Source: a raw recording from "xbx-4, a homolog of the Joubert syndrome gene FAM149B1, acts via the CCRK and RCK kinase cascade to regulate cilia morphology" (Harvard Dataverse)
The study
The authors film GFP-tagged XBX-4 in sensory cilia of live wild-type and dyf-18 mutant worms and use kymographs to measure particle velocities. DYF-18 is the worm CCRK kinase. Other movies in the set cover AWA and phasmid cilia.

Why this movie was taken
It belongs to the dyf-18 mutant amphid set, for comparison with wild type. It shows the head of a live dyf-18 mutant at the amphid cilia. Grey is GFP::XBX-4, expressed from the xbx-4 promoter (promoter and tag order inferred from the file name); dendrites and tissue autofluorescence may also appear. Single panel, one channel (488 nm), single plane, 512 x 512 px, 0.133 µm per pixel; 216 frames 0.301 s apart, 0 to 64.7 s. No stimulus is recorded; age, immobilisation and body orientation are unknown. Frames are lightly smoothed at one fixed contrast (gamma 0.5), so the brightest spots may clip; there is no bleach correction. The stack was probably motion-aligned, so shifting black edges and whole-image jumps or rotations may be artefacts. All deposited recordings are included, whether or not used for kymographs, so particle movement should not be assumed.

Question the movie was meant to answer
Where is GFP::XBX-4 in amphid cilia of a dyf-18 mutant, and does any of it move along them?

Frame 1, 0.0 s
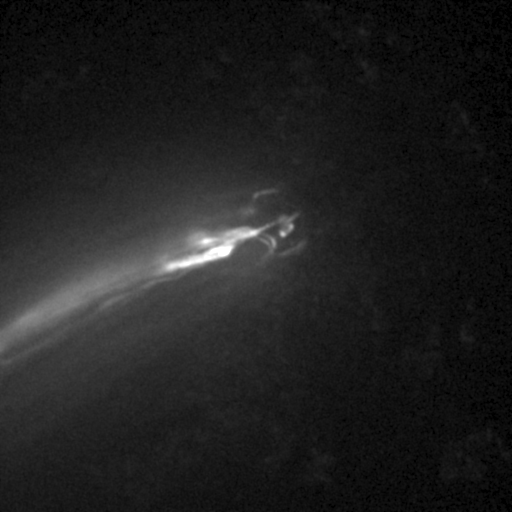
The amphid is a paired sense organ in the worm's head: sensory neurons send dendrites to the nose, where each ends in one or more cilia, many bundled in a channel formed by sheath and socket glia. These cilia are built and maintained by intraflagellar transport (IFT), in which kinesin-II and OSM-3 carry trains and cargo outward and dynein returns them. In other work, DYF-18 (CCRK) acts with the MAK-like kinase DYF-5 to restrain cilium length and keep the motors properly distributed. The movie asks where XBX-4 sits without DYF-18, and whether it still travels. At typical IFT speeds, about 0.5 to 1.3 µm/s, a particle would shift only 0.15 to 0.4 µm per frame, so it should be trackable.

GFP::XBX-4 is strongly concentrated in what is probably the amphid ciliary bundle, against much weaker dendrite-like strands behind it, so loss of DYF-18 has not abolished this enrichment. The bundle tapers into a thin process toward the nose. Curved filaments and a small bright knot nearby may be bent distal cilia or the cilia of other head neurons. The brightest stretch, roughly 10 µm long, may be clipped, which could hide particles or ciliary bases within it. One frame cannot show transport.

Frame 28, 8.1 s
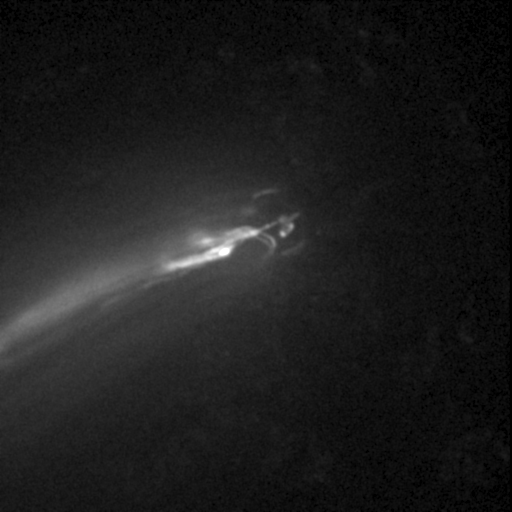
Some GFP::XBX-4 travels outward through the dyf-18 cilia during these 8 s, while most of it stays put. A faint patch leaves the knob side of the ciliary bundle at about 1 s and advances some 2.5 µm toward the nose at 0.4 µm/s. A second runs about 2.4 µm along the outer curved filament between 3 and 5 s, at roughly 0.9 µm/s. Steady outward runs are what trains of intraflagellar transport (IFT) would produce. In other work kinesin-II alone moves at about 0.5 µm/s [PMC7018031] and trains accelerate as OSM-3 replaces it [PMC11043347], so the two speeds may reflect different ciliary regions. The motors are not labelled here.

The bundle, thin process and filaments keep their places, and none visibly grows or retracts. Signal dims in cilia, dendrite-like strands and surrounding tissue together, which fits photobleaching better than export of XBX-4.

The fading exposes a compact knob, about 1.5 µm across, at the nose-ward end of the brightest stretch. It was probably there before, hidden by clipping. It could be a ciliary base, a swelling where XBX-4 piles up, or overlapping cilia. A faint bead on the thin process stays in place.

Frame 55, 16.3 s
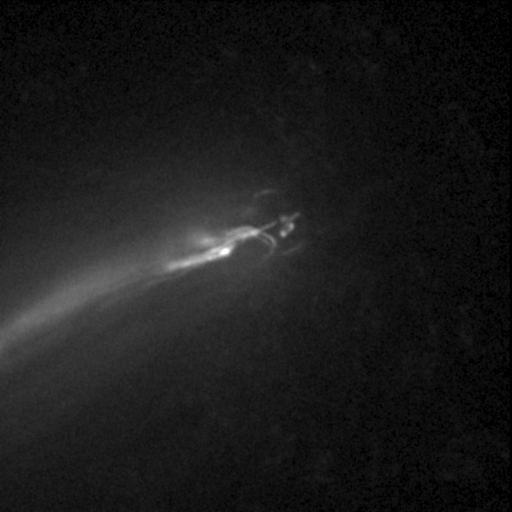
The dyf-18 cilia send a second patch of GFP::XBX-4 outward. It leaves the knob side of the bundle at about 11 s and covers some 2 µm toward the nose by 16 s, at close to 0.4 µm/s, the same course and pace as the first. A repeat on one path at steady speed argues for motor-driven transport, probably on a kinesin-II-like train, over random flicker or diffusion. The patch is only a few per cent brighter than the cilium beneath it, so it is lost when views seconds apart are compared.

Most XBX-4 still keeps its place: the bundle, knob and curved filaments hold their positions and shapes, and no cilium tip visibly advances or retreats. The knob therefore looks like a standing pool, though steady exchange of molecules would look the same.

Fading is now uneven. The dendrite-like strand beneath the bundle and the arched filament to one side lose more contrast than the curved pair, which fits small focal shifts on top of bleaching. A short dim gap opens in the thin process before the distal knot. A slight tilt out of focus could do this, and no moving patch is seen crossing it.

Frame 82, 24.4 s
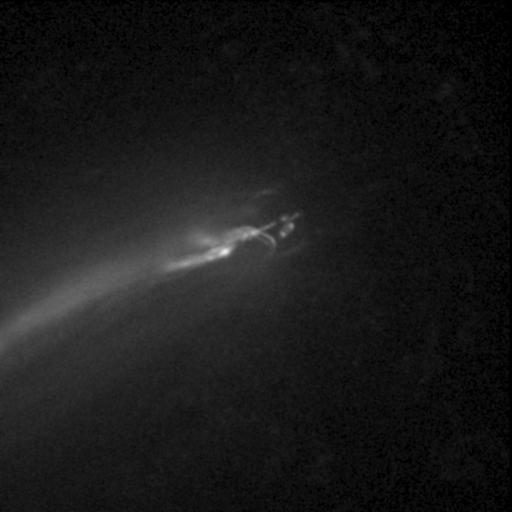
Outward transport of GFP::XBX-4 continues in the dyf-18 cilia. The patch that set off at 11 s nears the front of the bundle at about 19 s, and a third follows from 17 to 21 s at about 0.5 µm/s. From 21 s a patch runs out along the curved filament at about 0.7 µm/s. It may be the same cargo passing from bundle to filament, which would make them one continuous cilium, but the junction is too crowded to prove this. If so, the rise in speed would resemble the acceleration of trains as OSM-3 replaces kinesin-II in other work [PMC11043347].

These patches are faint against a stable background. The bundle, knob and filaments stay where they were, and no tip visibly extends or shortens. The knob dims with the bundle yet stays its brightest point, so XBX-4 is neither visibly building up nor dispersing there. As the glare falls, the bundle resolves into overlapping strands, probably several cilia side by side.

The gap in the thin process also stays put, with a dim spot beside it. The process more likely dips out of focus there, or two ciliary segments merely line up. The inner curved filament and the strand beneath the bundle keep fading, as bleaching and slight defocus would predict.

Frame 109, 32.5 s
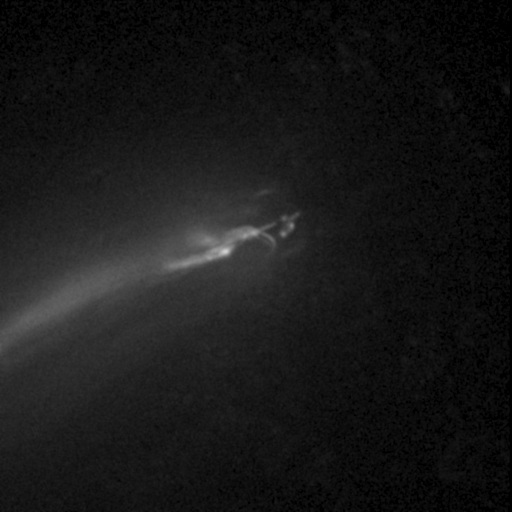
Outward movement of GFP::XBX-4 becomes hard to detect in the dyf-18 cilia. The patch on the curved filament fades near its far end at about 25 s, and no later one stands clear of the noise. Transport may have paused, but the cilia are also dimmer and losing focus, which would hide patches only a few per cent above their background.

The standing pool keeps its layout. The bundle, knob, gap in the thin process and curved filaments are all where they were, and no cilium visibly lengthens or shortens. The knob dims further with the bundle, with no sign of net accumulation.

In the small distal knot, the two lobes stay about 1.5 µm apart and remain joined, but the lower one, the brighter at the start, has faded to below the upper. Neither travels, so they look like fixed pools, perhaps local swellings or cilia crossing the focal plane, rather than moving IFT trains. A small tilt would dim one lobe more than the other; movement of XBX-4 between them is possible but cannot be shown here.

The inner of the paired curved filaments also becomes harder to make out, without a visible retreat of its tip.

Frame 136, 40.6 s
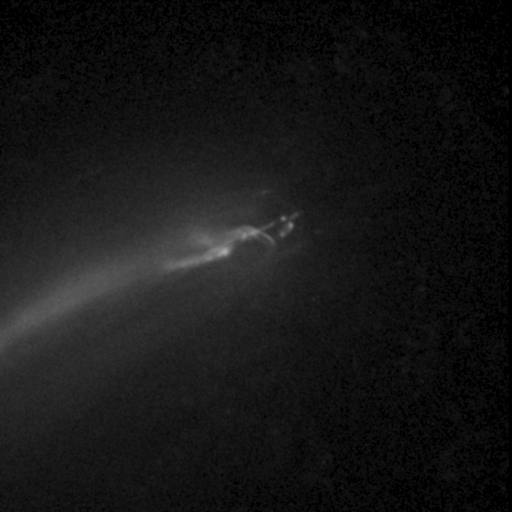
GFP::XBX-4 appears as a largely standing pool in these dyf-18 cilia: the bundle, knob and curved filaments hold their places for another 8 s while bleaching and defocus continue. The knob loses much of its lead over the rest of the bundle, which gives no sign of net accumulation there, although defocus would also lower it. Nearer the nose, the bundle looks more granular, but no outward run like those of the first 25 s can be picked out. As the cilia dim and blur, faint trains would be harder to see, so this is not evidence that transport has stopped.

The distal spots change unequally. The lower lobe of the knot keeps fading while the upper one holds its brightness, so the upper now clearly leads, and the two remain joined. Meanwhile the spot beside the gap becomes rounder and more distinct without moving. A slight tilt could do both; local exchange of XBX-4 is possible, but no particle is seen passing between them.

The curved filament's far end fades, more likely through defocus than shortening.

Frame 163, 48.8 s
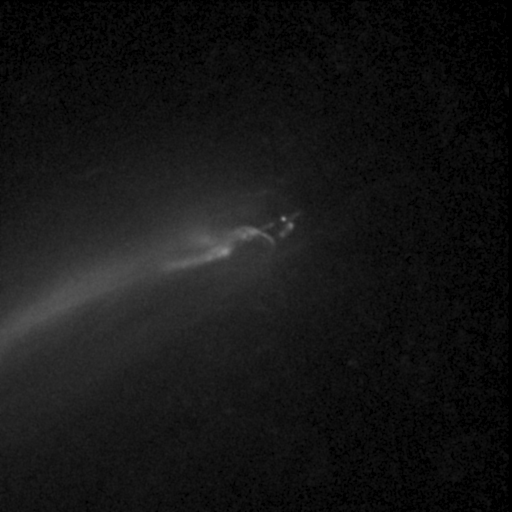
GFP::XBX-4 still forms a mostly standing pool in these dyf-18 cilia. The bundle, knob and gap in the thin process keep their places. The curved filament still reaches the same point, so no shortening is evident.

The spot beside the gap is the exception to the general fading. It was dim at 24.4 s and is now compact and the most distinct of the distal spots, while the thin process and the knot's lower lobe are fainter. It stays in place, so it is not a travelling IFT train. XBX-4 may be accumulating there, perhaps in a swelling or at a tip if cargo is returned poorly without DYF-18. However, no particle is seen arriving, and a small tilt bringing this spot into focus as its neighbours leave it would look the same.

The bundle's patches look smoother, and the faint filament to its side sharpens and blurs without lasting change, as focus shifts and bleaching predict. Brightness ripples on the curved filament lean weakly outward, at roughly 0.6 µm/s, as continuing transport would give, but no single one stands clear of the noise.

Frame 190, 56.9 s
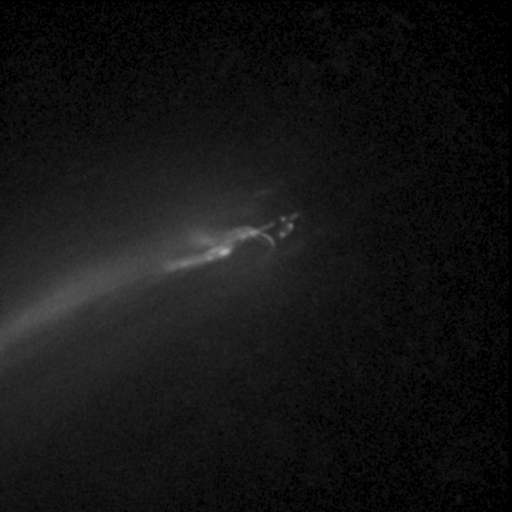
The worm's cilia most likely shift through the focal plane, through a small head movement or a slip of the mount, without XBX-4 relocating. The bundle and knob go on dimming slowly until about 55.5 s. Then within about 0.6 s the bundle, knob, thin process and faint filament beside them all become brighter or sharper together, and hold that level to 56.9 s. At typical IFT speeds a train would cover well under 1 µm in that time, so transport cannot refill structures spread over more than 10 µm at once. Bleached GFP would not recover this way either, so part of the earlier fading was defocus.

The spot beside the gap, brightest just before the step, loses about half its signal within it, while the knot's lower lobe becomes distinct again. This opposite change weakens the idea that XBX-4 was accumulating at that spot and favours tilt. The spots, gap and curved filament keep their places, so most XBX-4 still looks like a standing pool without DYF-18. No new particle can be followed in the blurred cilia before the step.

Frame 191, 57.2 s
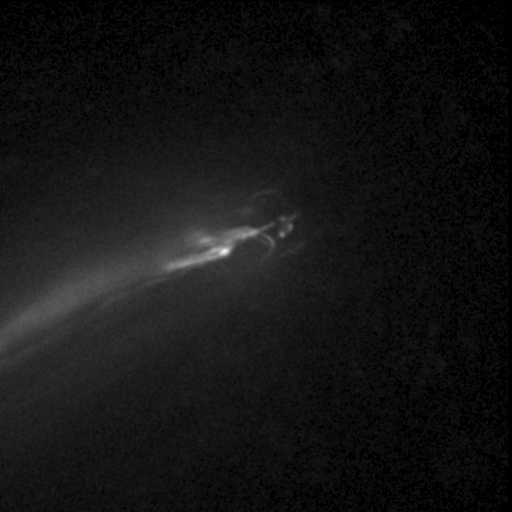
The dyf-18 amphid cilia shift abruptly through the focal plane again within this 0.3 s interval, probably because the worm's head twitches or rolls slightly, though a slip of the mount would look alike. XBX-4 comes into view together in the knob, the inner curved filament, the patch beside the bundle, the arched side filament and the dendrite-like strand behind it. A typical IFT train would advance only 0.15 to 0.4 µm in this time, so transport or regrowth cannot explain structures returning together over more than 20 µm.

The spot beside the gap, still compact at 56.9 s, blurs as the others sharpen, as expected if tilt carries it out of focus. The inner filament and strand were therefore not lost: bleaching had dimmed them, but defocus is what hid them. The knob's recovery likewise makes its earlier decline a poor measure of its XBX-4 content. The pool keeps its layout, and this step reveals nothing about transport.

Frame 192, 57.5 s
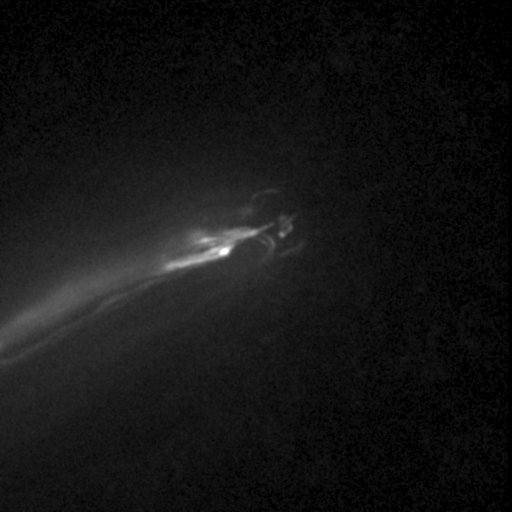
The dyf-18 amphid cilia are still passing through the focal plane, so the probable head roll or twitch carries on through a second frame. The GFP::XBX-4 knob and the patch beside the bundle brighten further, the paired curved filaments separate, and the arched side filament becomes a nearly complete arc. Meanwhile the spot beside the gap and the end of the thin process blur, as a continuing tilt predicts. Structures spread over more than 20 µm change together with almost no sideways shift (motion alignment may have removed some), far beyond the reach of IFT in 0.3 s.

The dendrite-like strand now runs almost unbroken up to the rear of the brightest stretch. It is probably a dendrite leading to these cilia, although overlap in depth could give the same view. Much weaker XBX-4 signal there supports ciliary enrichment without DYF-18, but no particle transport is revealed.

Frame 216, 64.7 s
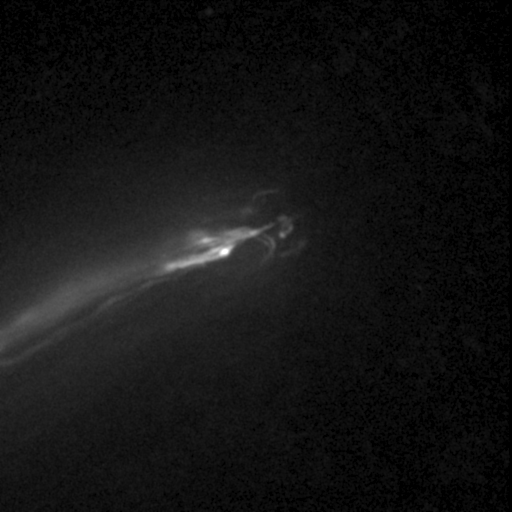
The dyf-18 amphid cilia have come back close to the focal plane of the first 10 s or so, and GFP::XBX-4 keeps the same layout for the last 7 s. The knob stays bright, the paired curved filaments stay separate and the dendrite-like strand remains visible. The return to an earlier view fits a head or mount that drifted and then relaxed, and shows that bleaching alone did not cause the earlier losses. The bundle remains dimmer than at the start, so bleaching was also real.

The distal knot reads as a hook joining its upper and lower spots, while the fine process beyond it is faint. The spots may be parts of one bent cilium crossing the focal plane, rather than separate pools, although overlapping cilia remain possible.

Over the recording, XBX-4 stays strongly enriched in the probable ciliary bundle without DYF-18, mostly as a pool with fixed positions. Against that pool, faint patches moved outward in the first 25 s at about 0.4 to 0.9 µm/s, so some XBX-4 was transported. No comparable run is clear in these last 7 s, a short window with fewer unbleached molecules, and no return toward the ciliary base was established.

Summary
Amphid neurons build and maintain their cilia by intraflagellar transport (IFT), and in other work DYF-18, with DYF-5, restrains cilium length [PMC9391949]. In this dyf-18 mutant, GFP::XBX-4 is concentrated in the probable ciliary bundle from 0 s, with much weaker signal in dendrite-like strands. In the first 25 s faint patches move outward: three through the bundle, from the knob toward the nose, at about 0.4 to 0.5 µm/s, and two along the curved filament at about 0.7 to 0.9 µm/s. Most XBX-4 stays in place. A compact knob, visible by 8 s as clipping eases, persists to the end. Signal then falls through bleaching and defocus until about 55 s, and runs can no longer be followed. In two steps, at about 56 s and 57 s, structures more than 20 µm apart return together, too fast for IFT, so the head or mount probably moved through focus, back near its early plane. No cilium visibly grew or shortened.

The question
The movie largely answers the question. Without DYF-18, XBX-4 still enriches in the probable amphid ciliary bundle, including the knob, thin process and nearby curved filaments, with little in dendrites (0.0, 24.4, 57.2 and 64.7 s). Some of it does move: outward runs of 2 to 3 µm at about 1 to 9, 11 to 19 and 17 to 21 s in the bundle, and at 3 to 5 and 21 to 25 s on the curved filament. Their speeds fit IFT, but the motors are not labelled. No return movement was established, and faint or fast trains could be missed, especially after 25 s. Individual cilia cannot be identified without a second marker. These speeds were not compared with wild type, so none of this can be assigned to the mutation.

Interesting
1. XBX-4 appears to move faster on the curved filament than in the bundle, and one patch may pass from one to the other near 21 s. In other work trains accelerate as OSM-3 replaces kinesin-II [PMC11043347]; different cilia could also explain it. I am confident of outward movement, less so of a shared path. Two-colour imaging with each kinesin, in both genotypes, would test this.

2. XBX-4 concentrates in a knob about 1.5 µm across. Patches leave its side toward the nose, so it may lie at or near a ciliary base; a swelling from poor cargo return or overlapping cilia would also fit. The site is certain, its cause is not. Transition-zone markers with wild-type controls would identify it; photobleaching it would measure exchange.

3. Several filaments curve away from the bundle, and the distal spots join into a hook after 57 s. They may be bent or misrouted mutant cilia, or normal cilia of other head neurons. I am moderately confident of the hook, but not of its origin. Z-stacks with cell-specific membrane markers in both genotypes would decide.

